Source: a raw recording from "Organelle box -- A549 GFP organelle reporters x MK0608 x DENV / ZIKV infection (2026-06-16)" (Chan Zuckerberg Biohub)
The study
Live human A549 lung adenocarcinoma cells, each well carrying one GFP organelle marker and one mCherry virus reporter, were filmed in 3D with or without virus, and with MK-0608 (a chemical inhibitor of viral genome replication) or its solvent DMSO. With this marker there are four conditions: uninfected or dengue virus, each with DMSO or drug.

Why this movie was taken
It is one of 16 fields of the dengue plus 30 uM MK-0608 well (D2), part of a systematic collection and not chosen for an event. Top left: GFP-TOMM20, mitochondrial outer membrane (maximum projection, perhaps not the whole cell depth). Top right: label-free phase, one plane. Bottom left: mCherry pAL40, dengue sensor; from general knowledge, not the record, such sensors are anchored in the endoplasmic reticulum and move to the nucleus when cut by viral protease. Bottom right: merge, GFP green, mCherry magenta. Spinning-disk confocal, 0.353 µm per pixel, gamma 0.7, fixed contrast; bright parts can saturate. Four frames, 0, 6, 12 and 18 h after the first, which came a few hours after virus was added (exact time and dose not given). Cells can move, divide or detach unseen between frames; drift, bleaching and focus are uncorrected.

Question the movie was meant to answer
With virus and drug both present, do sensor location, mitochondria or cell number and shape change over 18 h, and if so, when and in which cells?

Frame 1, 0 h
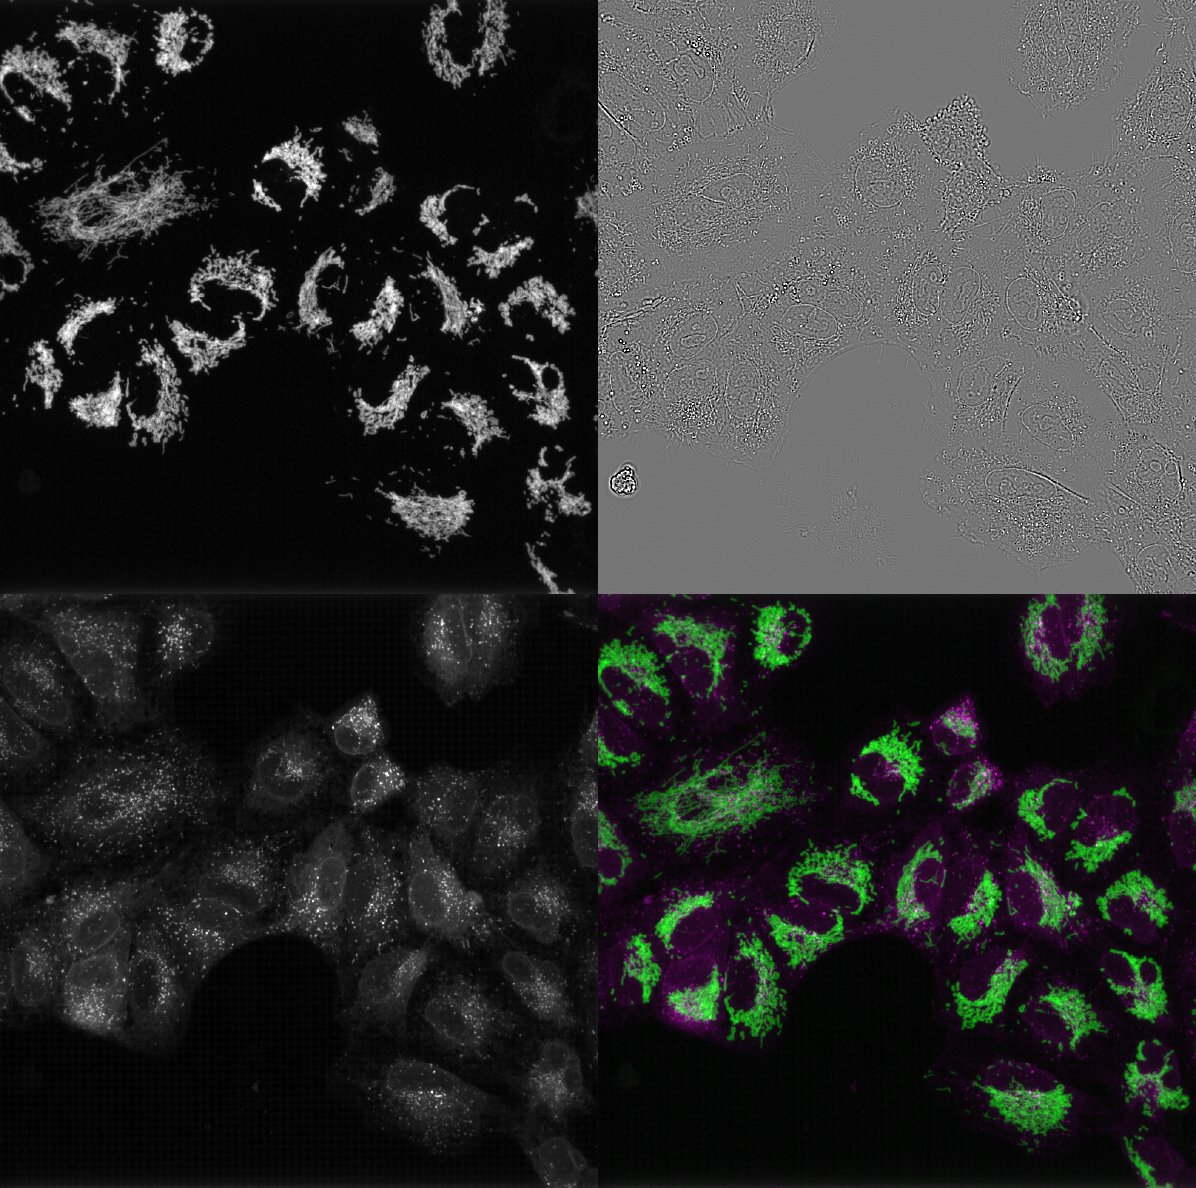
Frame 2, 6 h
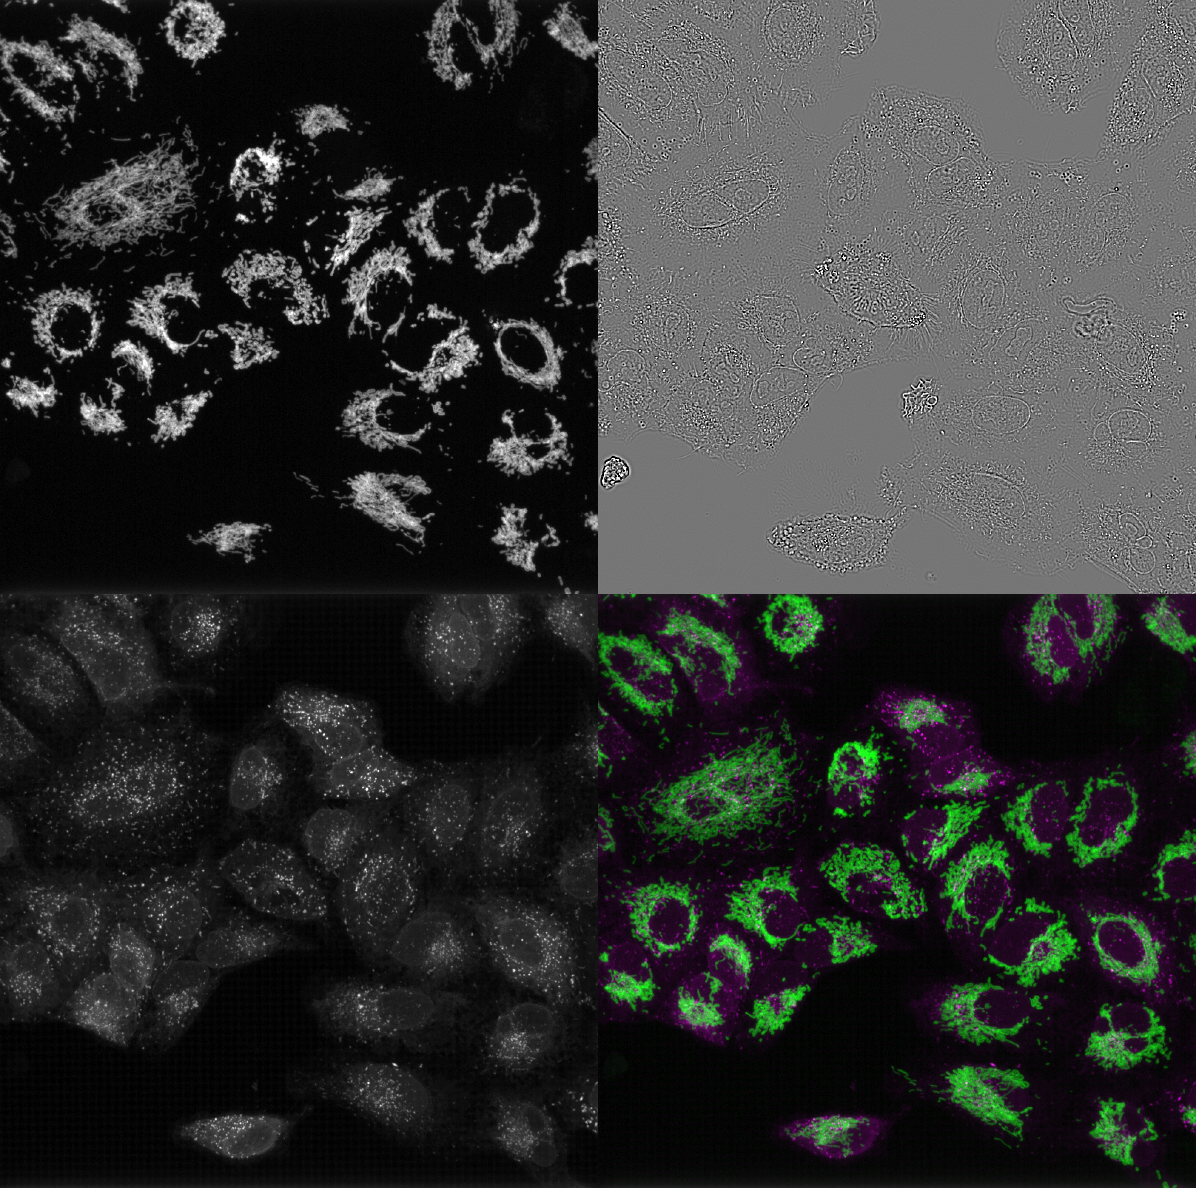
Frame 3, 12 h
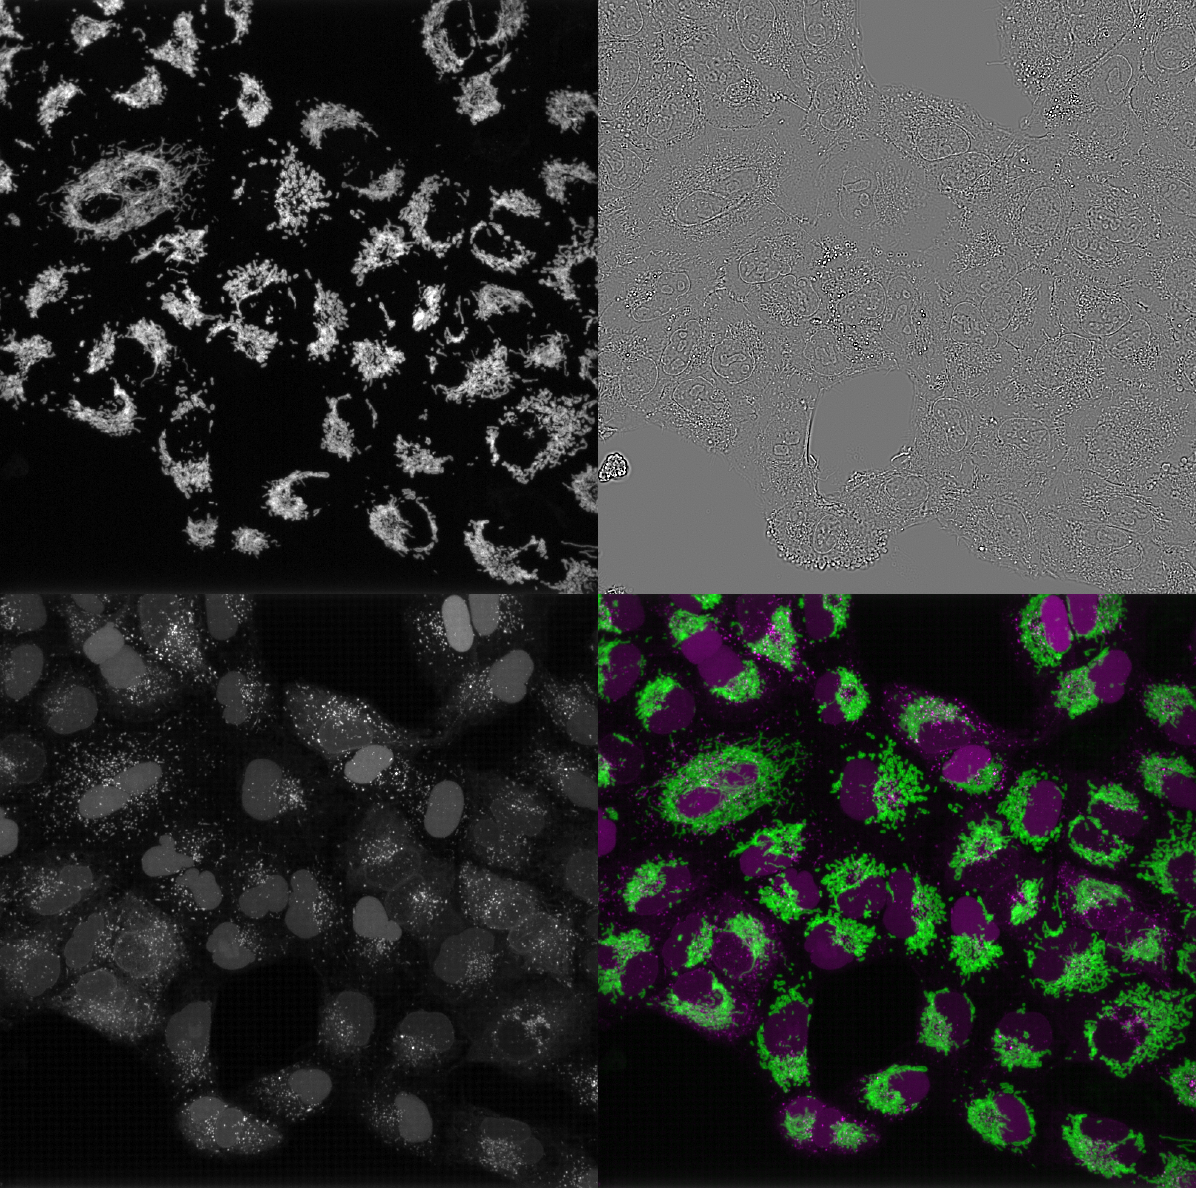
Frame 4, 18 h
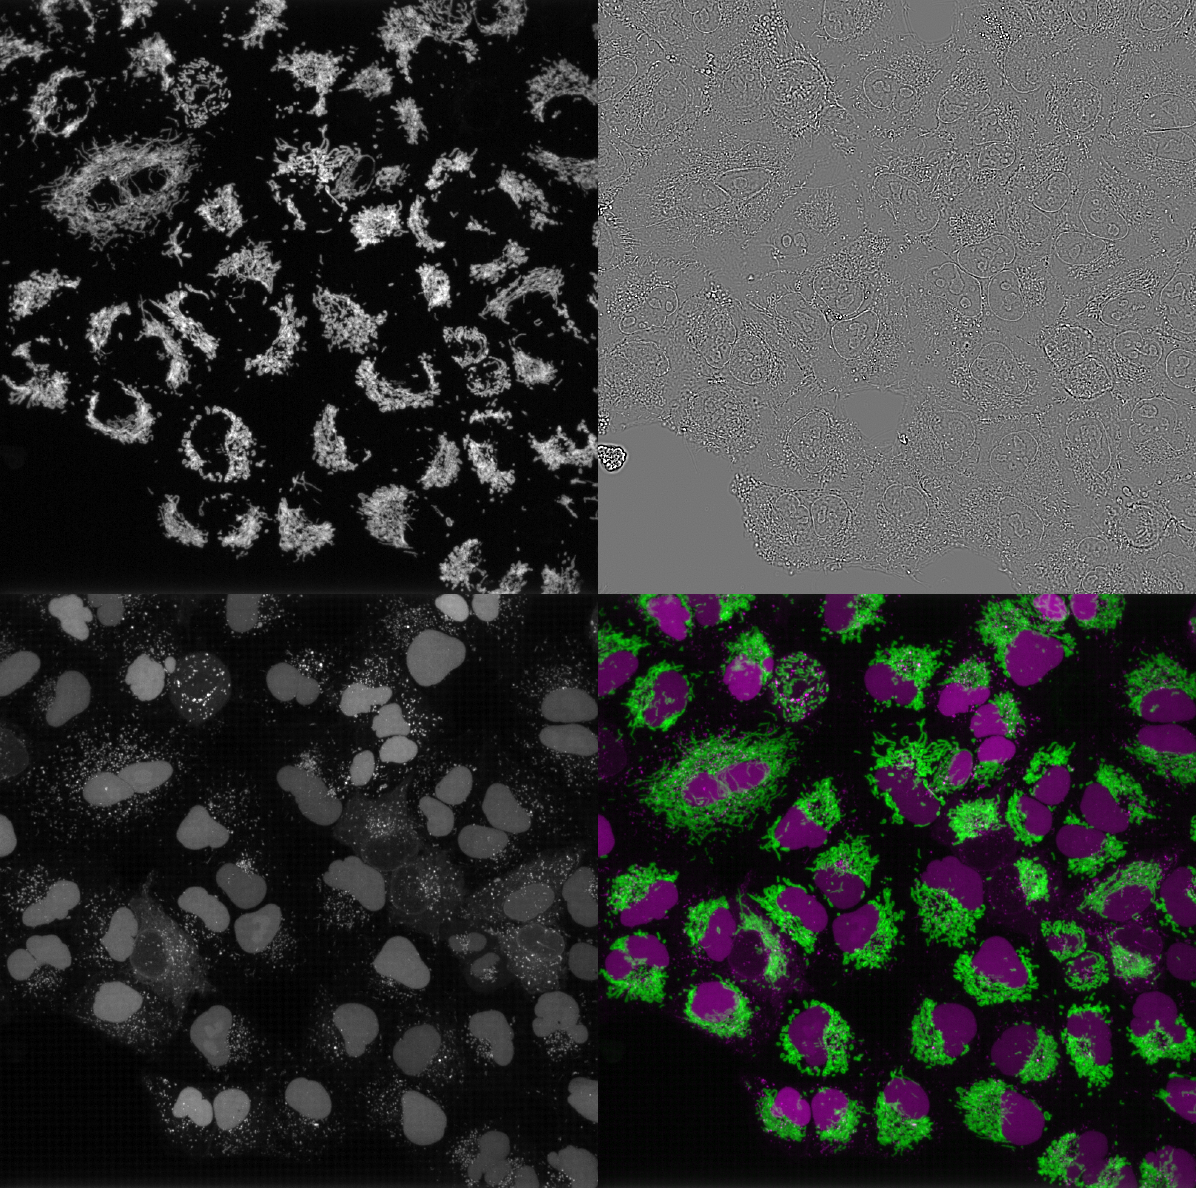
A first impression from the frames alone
Dengue sensor fills nuclei despite MK-0608, with a shared onset between 6 and 12 h. Seen: no clear nuclear sensor at 0 or 6 h, about 60% of nuclei clearly filled at 12 h, nearly all at 18 h and almost twice as bright. From the notes: uninfected fields with or without drug keep the sensor mainly cytoplasmic, and undrugged infected fields already have some filled nuclei at 6 h. Inference: a replication inhibitor seems to postpone the protease response rather than abolish it. Translation of incoming genomes alone, slow activation of the nucleoside to its triphosphate, or partial block could each explain this. A delay followed by near-complete conversion may mean that little protease is needed, so the sensor could hide a large fall in RNA.

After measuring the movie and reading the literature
Antiviral-treated dengue cells trip infection sensor hours later
In the one well given dengue virus plus a drug meant to block viral genome copying, the infection sensor still filled about nine in ten scored nuclei by 18 hours, roughly two to four hours later than in the one undrugged infected well; whether the drug caused the lag is untested.

Untested first: no movie here measures viral RNA, NS3 or drug activity, and each condition is one well. The cause of the lag is therefore inference.

Seen: the red dengue sensor (from general knowledge, held at the endoplasmic reticulum until viral protease cuts it) is cytoplasmic with nuclear rims at 0 and 6 h. It fills most nuclei at 12 h and 54 of 58 scored at 18 h. Detected filled nuclei number 2, 1, 27 and 43, the first two at false-positive level. Detected nuclei brighten 1.7-fold from 12 to 18 h, and diffuse cytoplasmic signal nearly halves. Saturation is negligible, and display, projection or bleaching cannot produce redistribution confined to infected wells.

Two further fields of the well repeat it (6, 6, 24, 40; 2, 6, 27, 46). Two undrugged dengue fields fill sooner (0, 10, 30, 38; 4, 12, 31, 35). Two uninfected fields, one with drug, never exceed six detections. At 18 h, 160 of 174 scored nuclei are filled with drug and 85 of 86 without, both upper limits. Interpolated half-times are 11.0-11.7 h against 8.4-8.7 h; across 12 detector settings the lag ranges from 2.0 to 4.2 h, less than one frame interval. Against a clean separation, dense drug field other4 has 38% leniently scored nuclei at 6 h, near the undrugged 44-46%. 'Shared onset' is not resolvable.

The best reading, about 50%, is partial inhibition, with a cumulative sensor catching up. Published EC50s of 5-15 uM (PMC4862633) put 30 uM only two- to six-fold above; yet 11 uM nearly removed Zika antigen in Vero cells. Incoming-genome translation alone fits less well, because a polymerase inhibitor should not delay it. Slow drug activation should spare the early phase, opposite to what is seen. A well difference (about 25%) cannot be excluded.

There is no source paper. The nearest opened work, FlavER (PMC9640912), shows the same readout without drug: onset about 8 h, half-maximal about 14 h after infection. A poorer cleavage site delays such a reporter by about 4 h, and its cleavage deficit is gone by 24 h (PMC12336820). What is left as new is only the course under MK-0608 in these A549 fields. Practical caution: read only at 18 h, this sensor would make the drug look nearly inactive. Replicate wells with RNA and NS3 measurements would settle it.

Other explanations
1. Well difference (dose, density, start time) with little or no active drug, about 25%. One well per arm; dose and drug timing unstated. All three drug fields lag both undrugged fields, but this cannot separate drug from well.
2. Translation of incoming genomes alone under a complete block, about 15%. Such protease should start early and not be delayed by a polymerase inhibitor; nothing clear is seen at 6 h in D2_2 and nuclei brighten to 18 h. Slow accumulation of cut sensor keeps it alive.
3. Slow activation to the triphosphate alone, about 5%. Predicts early fill like control, then arrest; the reverse is seen.
4. Drug toxicity, culture time or mitosis, <3%. Uninfected drug field B2_7 does not fill.
5. Display, projection, focus, bleaching or saturation artefact, <2%.

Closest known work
Nearest opened: PMC9640912 (passages), FlavER, an ER-anchored dengue protease reporter moving to nuclei of live U2OS cells; onset ~8 h and half maximum ~14 h after infection, none in mock. Same readout; no polymerase inhibitor in the passages read. Left as new: only the course under MK-0608 in A549.
PMC12336820 (passages): a ~4 h delay for a poor cleavage motif in such reporters; a cleavage difference at 12 h is gone by 24 h. Same lesson, different cause.
PMC4862633 (passages): same drug against Zika in Vero; potency kept when added up to ~10 h; different virus, cells, endpoint.
PMC5697845 (opening only): NS3-cleaved Cre sensor for dengue.
PMC7229856 (opening only): NS5 represses translation of viral genomes; bears on rival 2.

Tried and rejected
Early detectors picked perinuclear puncta, giving false counts in uninfected fields; I restricted to larger, smooth, high-ratio objects and added hand-placed points. Residual false positives are 0-6 per frame, and some lobed or dim nuclei are missed. The hand score also gives false positives (5 of 24 at 0 h) and misses some unconverted cells at 18 h. Checks failed on a missing import. A sixth movie was refused, so D2_12, A2_6 and B2_0 were not examined. Mitochondrial shape was not analysed; cells were not tracked.

